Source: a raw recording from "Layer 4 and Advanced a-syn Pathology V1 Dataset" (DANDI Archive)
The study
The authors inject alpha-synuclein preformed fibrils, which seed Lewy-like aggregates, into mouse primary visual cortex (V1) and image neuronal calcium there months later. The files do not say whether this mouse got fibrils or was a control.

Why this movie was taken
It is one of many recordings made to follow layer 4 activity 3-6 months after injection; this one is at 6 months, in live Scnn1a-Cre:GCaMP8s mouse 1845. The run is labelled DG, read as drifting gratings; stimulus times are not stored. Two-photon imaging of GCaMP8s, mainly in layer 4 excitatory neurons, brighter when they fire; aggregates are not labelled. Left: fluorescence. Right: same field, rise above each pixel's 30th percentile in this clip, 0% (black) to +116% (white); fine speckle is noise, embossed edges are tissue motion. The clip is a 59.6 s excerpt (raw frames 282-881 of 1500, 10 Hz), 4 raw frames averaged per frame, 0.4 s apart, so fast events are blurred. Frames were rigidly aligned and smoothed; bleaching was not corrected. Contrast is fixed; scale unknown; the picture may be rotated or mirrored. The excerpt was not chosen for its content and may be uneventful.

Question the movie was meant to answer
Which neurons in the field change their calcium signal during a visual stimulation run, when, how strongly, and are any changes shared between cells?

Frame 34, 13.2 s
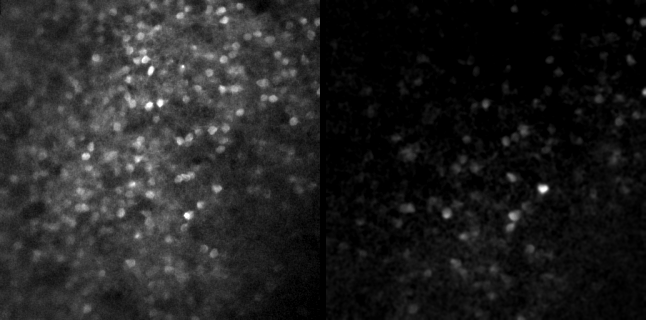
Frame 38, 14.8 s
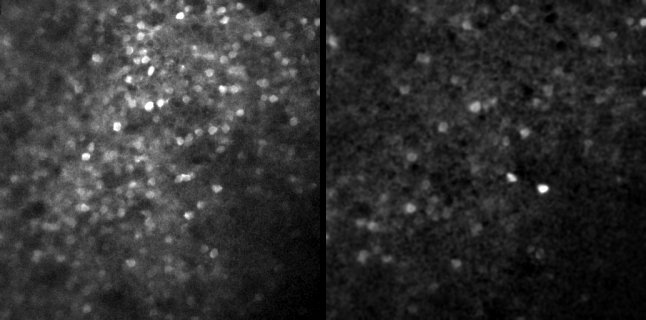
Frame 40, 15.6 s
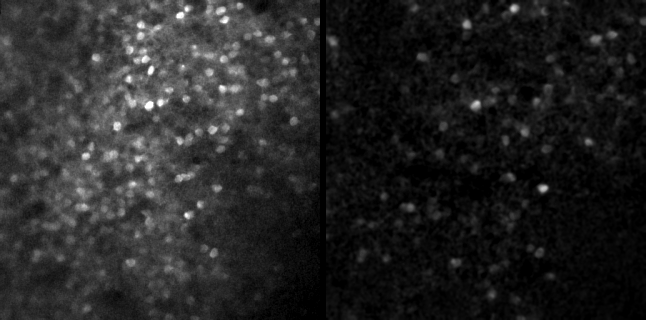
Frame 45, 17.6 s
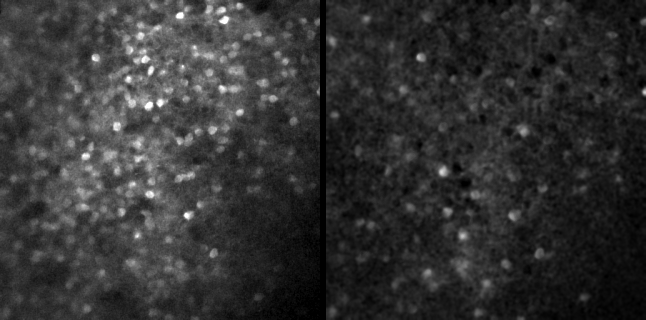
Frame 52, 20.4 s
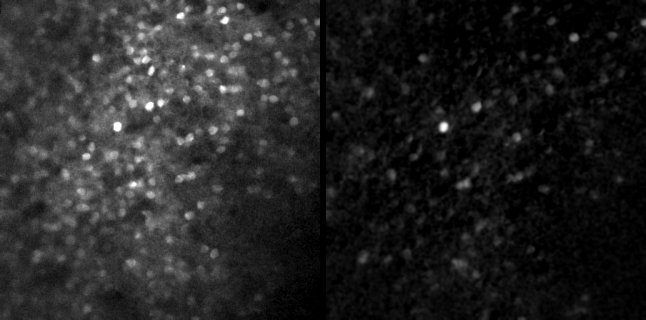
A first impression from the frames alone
One neuron stays raised for about 17 s after its initial bursts, with a low plateau the notes treated as finished. Seen: after near-saturating at 13.2 and 14.8 s, this soma can be found at the same place in every sampled close-up through 30.4 s (16.8, 17.6, 18.4, 20.4, 22.0, 23.6, 25.2, 27.2, 28.0, 28.8, 29.6 s, faint at 30.4 s). It brightens again near 25.2 s and is not evident at 31.2-34.0 s. Note 5 called it silent at 11.2 s. The notes follow its decay only to about 17 s and do not identify the long tail as the same cell. Known: GCaMP8s in V1 halves in a fraction of a second, so a long tail needs continuing calcium entry or slowed clearance. Inference: the cell may enter a persistent low-rate firing state started by a burst, or may have impaired calcium handling. Either would matter in a model that may carry alpha-synuclein. The plateau also crosses very dark tissue epochs (22.0, 25.2, 29.6 s), so general brightening does not explain it.

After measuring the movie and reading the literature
One visual neuron fires two separate long bouts
A brain cell that seemed to stay lit for 17 seconds after a burst had in fact lost about nine tenths of that rise within 5 seconds, then climbed into a second bout of about 8-10 seconds that ended quickly, so this one recording gives no sign of slow calcium clearance or of one unbroken afterglow.

What could not be tested comes first: stimulus times, behaviour, spikes, true focal depth and treatment are all missing, and only one cell with one pair of bouts in one 60 s clip is at issue. One control came out partly against a clean reading: how well each frame matches the mean image rises and falls slightly with the cell (Spearman 0.51 at 17-31 s with the cell masked), so focus may supply up to about half of the second bout's size.

The first reader saw one neuron flare at 13-15 s and remain visible to about 30 s, and suggested persistent firing started by a burst or poor calcium handling. The cell is real and correctly followed: same position throughout, and matching footprints, 0.97, for the early and late signal.

But it is not one tail. With local background removed, the cell runs near 146 units before the burst, reaches 463, and by 19.2-21.2 s has lost about 91% of the burst rise. It climbs again to 355 at 25.6 s, stays raised to 30.0 s, and falls to 113 by 31.2 s. Six other measurement choices give the same order, as does removing focus measures, at half size. The cell was also active earlier and at 32.4 s. The reader's still frames gave no plot of the dip.

The shape speaks against slow clearance. A decay fitted from the first burst predicts almost nothing at 25.6 s, and the cell's eight measured falls halve in 0.30-0.96 s, typical for the field. That measure favours fast falls, and a single fit to 14.8-20 s is slower, but small transients lie inside that stretch.

Persistent firing set off by a burst is weak. This cell is top of 31 bursts in the field for later activity, but its second peak has no such sequel. Over five movies with qualifying bursts, 18 of 113 are followed by raised activity; random times in the same cells, in the four movies tested, predict about 13.5 of 112.

Averaging four frames hides single spikes and blurs gaps, but cannot create an 8 s bout or the dip, each several frames long. The 30th-percentile baseline and ceiling of the right panel do affect how raised the cell looks there; the left panel avoids both. The excerpt hides whether such bouts recur.

The plain reading is two bouts in a busy cell, cause unknown. The nearest paper opened, PMC8643497, reports unchanged transient decay in another fibril model. No source paper was found. Nothing new is established.

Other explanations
1) Slowed calcium clearance: about 3%. For: single-exponential fit from 14.8 s gives tau 2.1-3.0 s (half up to 2.1 s), longer than most falls in the field (90th percentile 1.66 s). Against: small transients at 16.4 and 18.8 s lie inside that stretch; the 14.8 s fall itself halves in 0.90 s; tau 0.77 s at 30 s; the extrapolated decay predicts 158 at 25.6 s where the ROI shows 370. Caveat: my fall measure takes drops >0.3 dF/F within 4 s, which favours fast falls.
2) Burst-started persistent firing: about 8%. For: 1st of 31 bursts in the field for later mean rise, joint 2nd-3rd for time raised. Against: the break at 20 s; no tail after its own 25.6 s peak (0% of time raised); 18 of 113 bursts against about 13.5 expected by chance. No stimulus times, so a stimulus trigger cannot be separated.
3) Focus, motion or neuropil as the sole cause of the second bout: about 7%. For: template match rho 0.51-0.55. Against: survives regression at half size; field median rho is -0.02; changes in match are only 0.007.
4) Overlapping second cell: about 2%. Footprints match at 0.97 and the dim neighbour above does not carry the bursts.
5) Grating-locked or shared drive (within the best explanation): not testable. Population onsets show no significant period (0.25 v null 95% 0.27). A cell at (215,187) also dips at 19-21 s and is high at 25-30 s (354, then 579; full r 0.31), which fits either partly shared drive or shared focus.

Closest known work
Nearest: PMC8643497 (opened, passages): awake two-photon imaging of layer 2/3 somatosensory neurons 9 months after striatal fibrils; more and larger transients, decay kinetics unchanged; it cites slower decay in an alpha-synuclein overexpressor. Same: fibril model, transient decay. Differs: area, layer, sensor (GCaMP6s), known controls.
PMC10060165 (opened, passages): jGCaMP8 sensors, including V1 with gratings; 8s is slower than the others in V1, 198 ms half-decay in a fly assay. Its V1 median for 8s was cut off in what I read.
PMC5030095 (opened, passages): 47% of V1 excitatory cells are locomotion responsive during visual stimulation, layer 4 similar to layer 2/3. Same: layer 4 activity varies with state. Differs: no behaviour here.
PMC6971207 (opened, passages): layer 4 imaging with gratings; no post-burst tails in passages read.
Left as new: nothing that one cell can establish.

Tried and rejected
Single-exponential tail (fails at 25.6 s). Non-negative AR(1) deconvolution: overfits (a spike in nearly every frame), so not evidence either way. Shared event: best correlation in 19-31 s is 0.45 with a distant cell; best full-clip 0.62 with a cell at (213,121), falling to 0.25 in that window. Population stimulus period: not significant. Same cell in this mouse's other movies: fields do not match. Longest-stay measure: 5.6 s, rank 30 of 71 active cells, so unremarkable by that measure. Burst against random times: no clear excess. Not possible: 10 Hz trace over 1500 raw frames, z-stack focus check, stimulus alignment, treated against control.

